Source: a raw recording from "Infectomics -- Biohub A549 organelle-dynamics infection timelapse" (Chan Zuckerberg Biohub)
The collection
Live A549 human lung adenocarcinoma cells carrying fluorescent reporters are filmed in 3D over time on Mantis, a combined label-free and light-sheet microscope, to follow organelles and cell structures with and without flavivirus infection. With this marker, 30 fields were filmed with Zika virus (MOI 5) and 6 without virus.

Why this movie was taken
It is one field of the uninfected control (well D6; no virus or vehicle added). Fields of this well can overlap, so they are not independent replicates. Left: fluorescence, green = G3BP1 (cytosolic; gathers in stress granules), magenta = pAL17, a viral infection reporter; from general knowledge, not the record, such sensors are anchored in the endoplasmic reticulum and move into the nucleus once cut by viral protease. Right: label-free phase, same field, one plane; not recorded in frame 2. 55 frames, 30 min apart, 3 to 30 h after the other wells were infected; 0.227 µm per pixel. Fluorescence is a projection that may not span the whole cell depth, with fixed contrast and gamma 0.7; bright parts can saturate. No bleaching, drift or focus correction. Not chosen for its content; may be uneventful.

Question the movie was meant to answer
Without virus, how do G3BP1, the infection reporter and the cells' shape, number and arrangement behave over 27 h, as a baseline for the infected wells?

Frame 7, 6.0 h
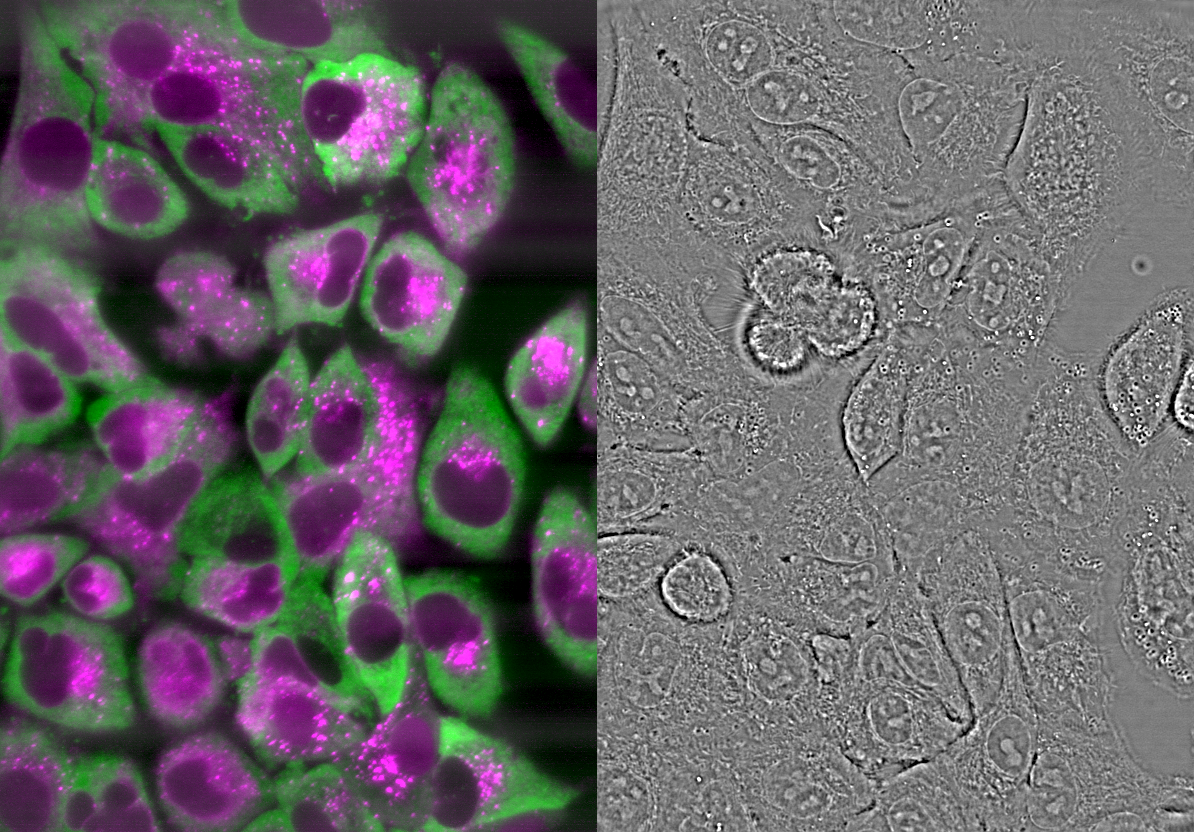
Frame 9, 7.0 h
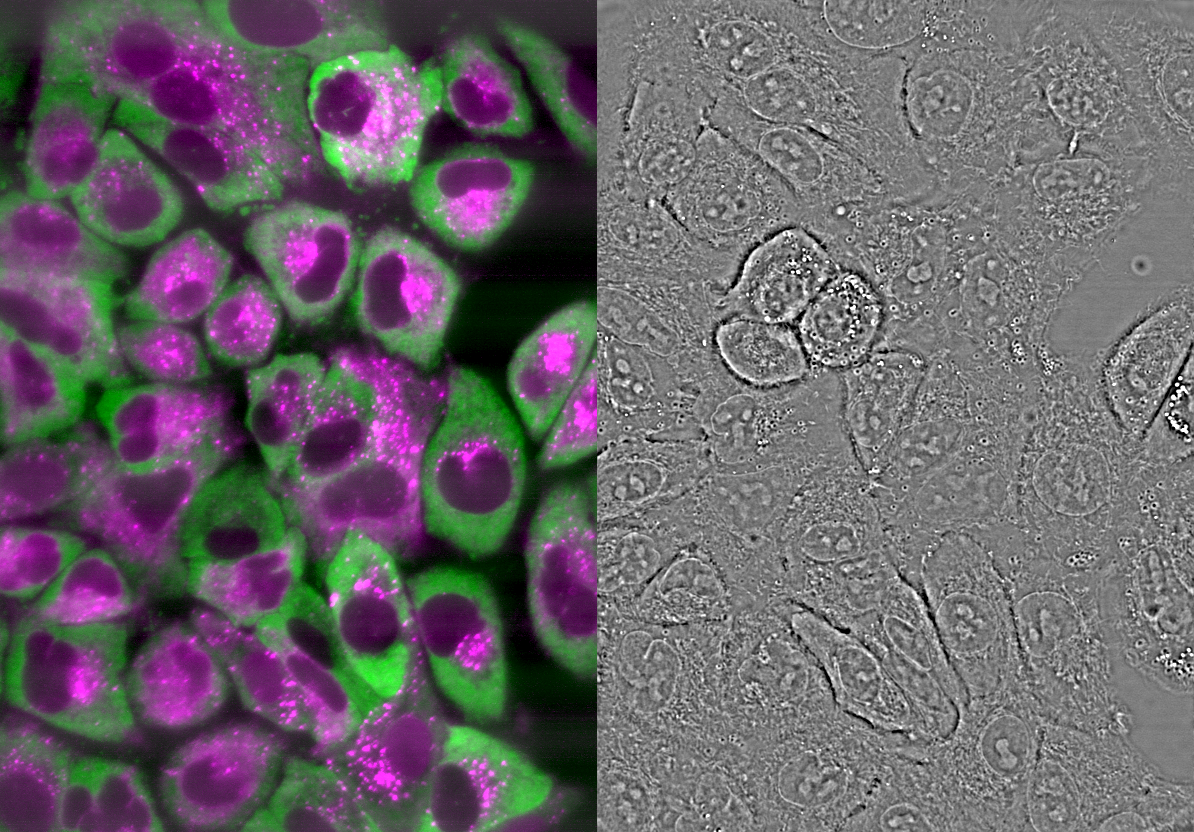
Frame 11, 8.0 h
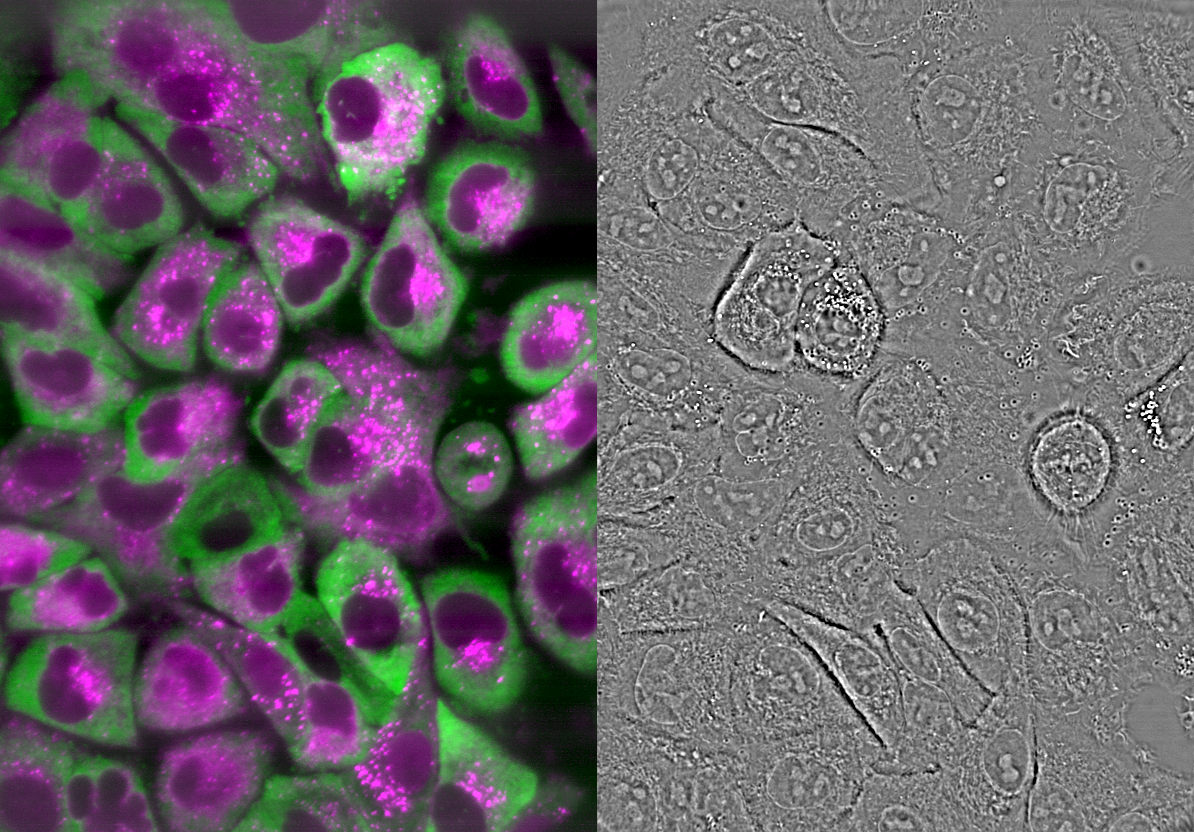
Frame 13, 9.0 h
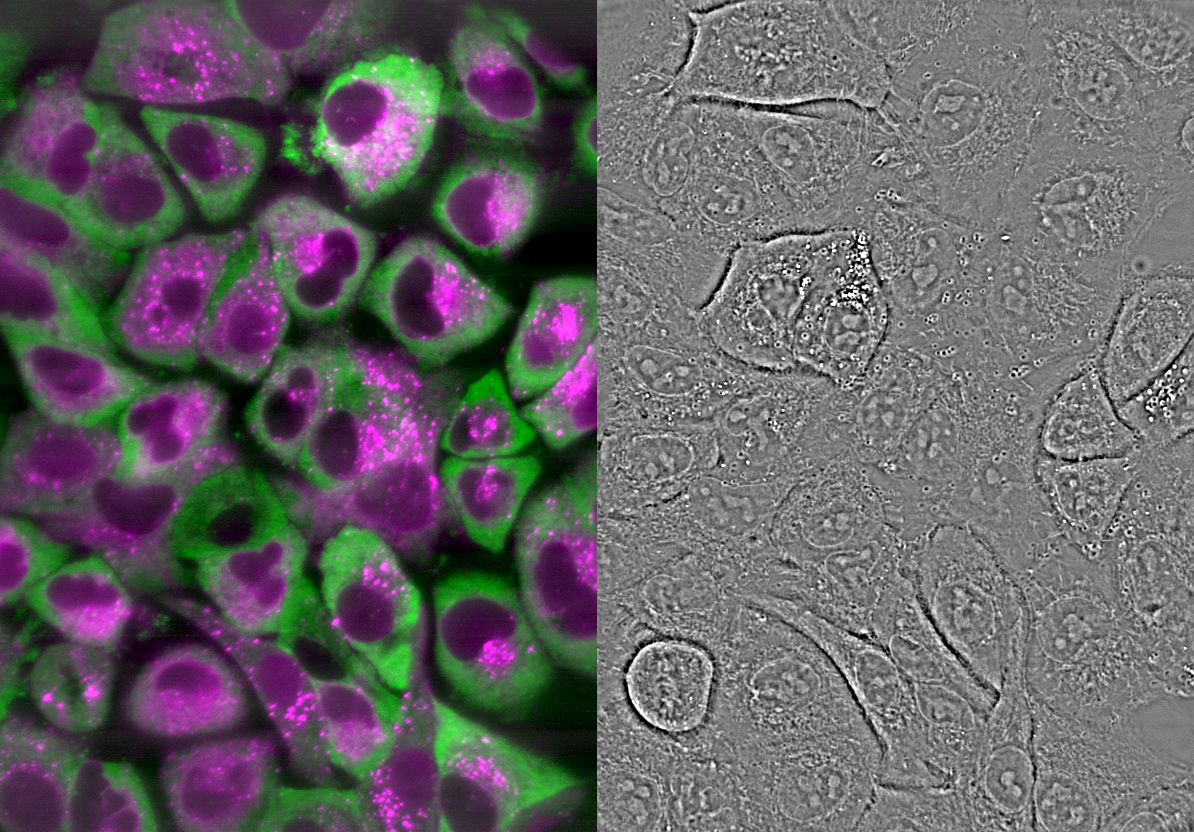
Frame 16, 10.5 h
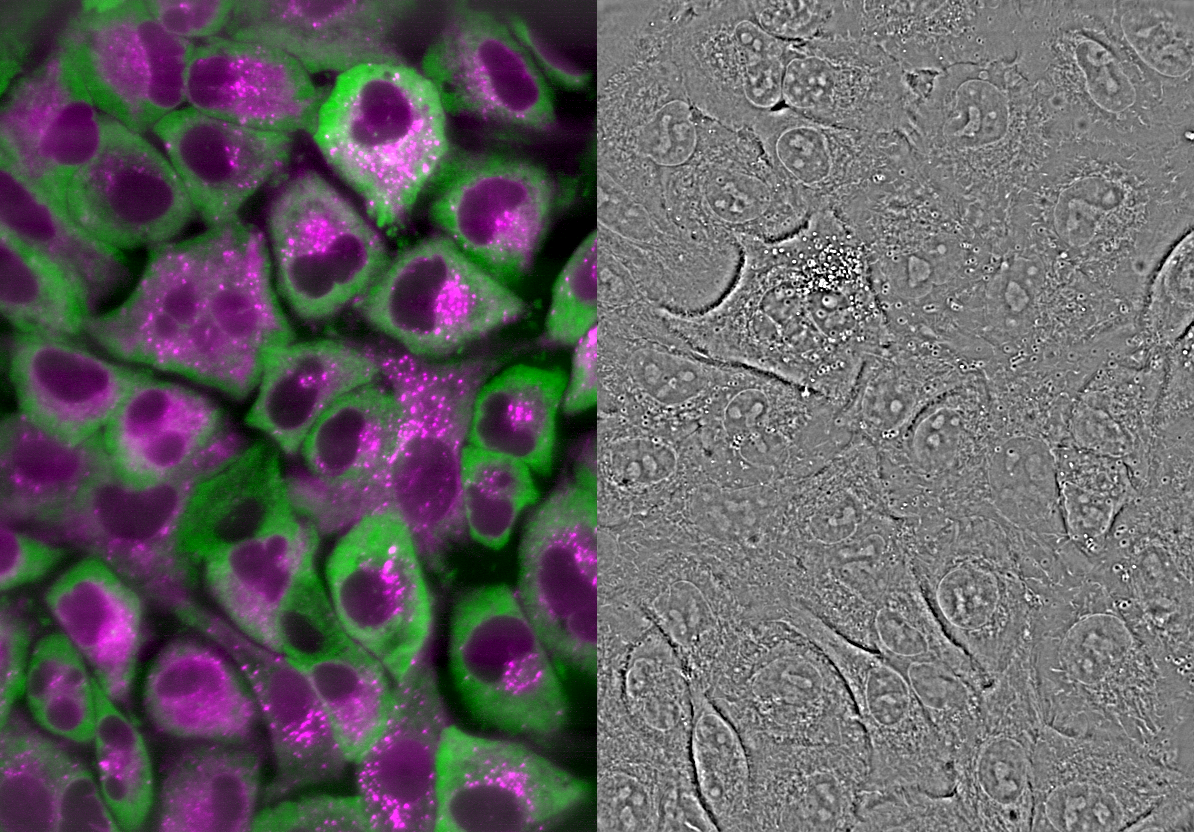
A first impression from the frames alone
A three-way division reverses into one multinucleate cell that survives to the end without virus. The frames show one cell round into three lobes at 6.0 h and form three compact nucleated bodies by 7.0 h. The bodies lose their mutual borders stepwise between 7.5 and 9.5 h, then spread as one cell with about four nuclear profiles and do not visibly divide again by 30 h. From known biology, multipolar mitosis often ends in failed abscission. I infer extra centrosomes, furrow regression and possible arrest. The sequence from apparent separation to rejoining is captured in one lineage, and endpoint images could mistake the result for virus-induced syncytium formation.

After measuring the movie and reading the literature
Three-way cell division undone, without any virus
In an uninfected dish, one large lung cancer cell that already appeared to have two nuclei split into three bodies, which merged back within about three hours into a single cell with about four nuclei that stayed intact to the end of filming.

The decisive tests could not be run. There is no membrane, midbody, DNA or centrosome marker, no 3D stack, and 30 minutes pass between frames. What follows is a firm observation of one cell with an inferred mechanism.

An unusually large, pAL17-rich cell in an uninfected A549 well becomes a three-lobed clover at 6.0 h and three bodies separated by dark gaps at 6.5 h. The two left bodies merge by 7.5 h; the G3BP1 dip between them falls from 0.42 to 0.14. The right body keeps a visible border to 9.0 h and loses it by 9.5 h. That second timing is by eye: the dip metric disagrees, falling to zero against one neighbour at 8.0 h and rising again after the merge, because nuclei and overlapping edges enter the line. The merged cell spreads as one outline with about four clustered nuclear profiles and is still intact at 30 h. Arrest is not shown, since 20 h is about one cell cycle.

Projection alone could make stacked cells look merged. Against that, single-plane phase and fluorescence agree, and field_D_6_0006, shifted by 280 pixels, shows the same cell passing through the same sequence. That is confirmation, not a replicate.

The first reader missed that the mother already has two nuclear profiles and covers about three times the area of the one neighbour measured. A binucleate, probably tetraploid mother would explain a three-way division, but ploidy and centrosomes are untested.

The three-body event was not found again in five other movies. A related event was: in field_D_6_0002 a large binucleate cell was cut into two bodies that rejoined, ending with about three or four nuclear profiles. A third binucleate cell divided and did not visibly rejoin. So 2 of 3 such mothers, picked by eye in one well, rejoined. None was noticed in field_D_6_0007 or one Zika field. This is no rate and no comparison between conditions.

Incomplete abscission with furrow regression is likeliest (about 80%); true fusion after full separation (about 15%) remains open.

The process is already in print. In chrysotile-treated lung cancer cells, multinucleated cells split into two to four daughters that often fuse again into multinucleated cells (PMC4891019; also PMC3071733). Spontaneous tripolar mitosis with failed cytokinesis is reported in PMC13325660. Only an untreated A549 example remains new, and a change of cell line adds little. The archive record reports none of it.

The use is a caution: in this well at least one multinucleate cell arose by failed division without virus, so an endpoint image of such a cell is not proof of a syncytium.

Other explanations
1. True re-fusion of daughters after complete abscission. For: dark gaps at 6.5 h. Against: the bodies stay together, the first merge comes within about 1 h, and only these sisters merge. Membrane and midbody test cannot be run here. About 0.15.
2. Three overlapping, still separate cells. For: the fluorescence is a projection and the phase a single plane. Against: borders vanish in both channels and both views, nuclei cluster, and one outline moves as a unit for 20 h. The decisive test, the 3D stack, was not available. About 0.04.
3. Optical or splicing artefact. Against: same sequence in the overlapping field. About 0.01.
4. Virus-induced syncytium. Against: the well had no virus and the lineage shows a division. Below 0.01.
Separately, imaging light or reporter stress as a cause of the failed cytokinesis cannot be told from spontaneous failure; there is no non-imaged control.

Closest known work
Nearest: PMC4891019 (opened, passages). RPE-1 and LC-HK2 lung cancer cells with chrysotile: multinucleated cells enter multipolar mitosis, divide into 2-4 daughters, 'often followed by cell fusion, generating bi or multinucleated cells' (Fig 3C, E, F by the text). Same: multinucleate mother, multi-way split, rejoining, lung cancer. Differs: asbestos fibres, not A549. What is left as new: only an untreated A549 example, n = 1 cell.
PMC3071733 (opened, passages): chrysotile-treated HK2 lung cancer cells; three daughters of tripolar mitosis stay apart or two fuse during cytokinesis; four merge into two. Differs: treated, partial merging.
PMC13325660 (opened, passages): spontaneous tripolar mitosis; about 75% of one class (TP-NC) polyploid, attributed to cytokinesis failure, with live imaging (Fig S8 by the text). Same: no drug. Differs: the passages read do not mention A549.
PMC6721694 (opened, passages): heat-stressed MGC-803 and MCF-7; polyploids from cytokinesis failure or fusion have more multipolar than bipolar divisions. Supports the inferred route.
PMC2289843 (opened, passages only): multipolar mitoses in cancer cells; the passage returned did not address rejoining.
PMC6199859 (search abstract only): staurosporine makes A549 polyploid giant cells; not spontaneous.

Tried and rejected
Three-body cluster at the right edge of the main movie at 29.5-30 h: a round cell made two daughters beside an unrelated rounded neighbour. Top binucleate cell in field_D_6_0006 as a third rejoining: it divided in two and did not visibly rejoin, judged from fluorescence only because the phase sheet was not displayed. The G3BP1 dip for borders of the right-hand body: inconsistent with the visible border, confounded by nuclei and overlap. Fall in pAL17 (box mean 122 to 65, field 83 to 74): not pursued; the fixed box includes neighbours and the cell flattens.

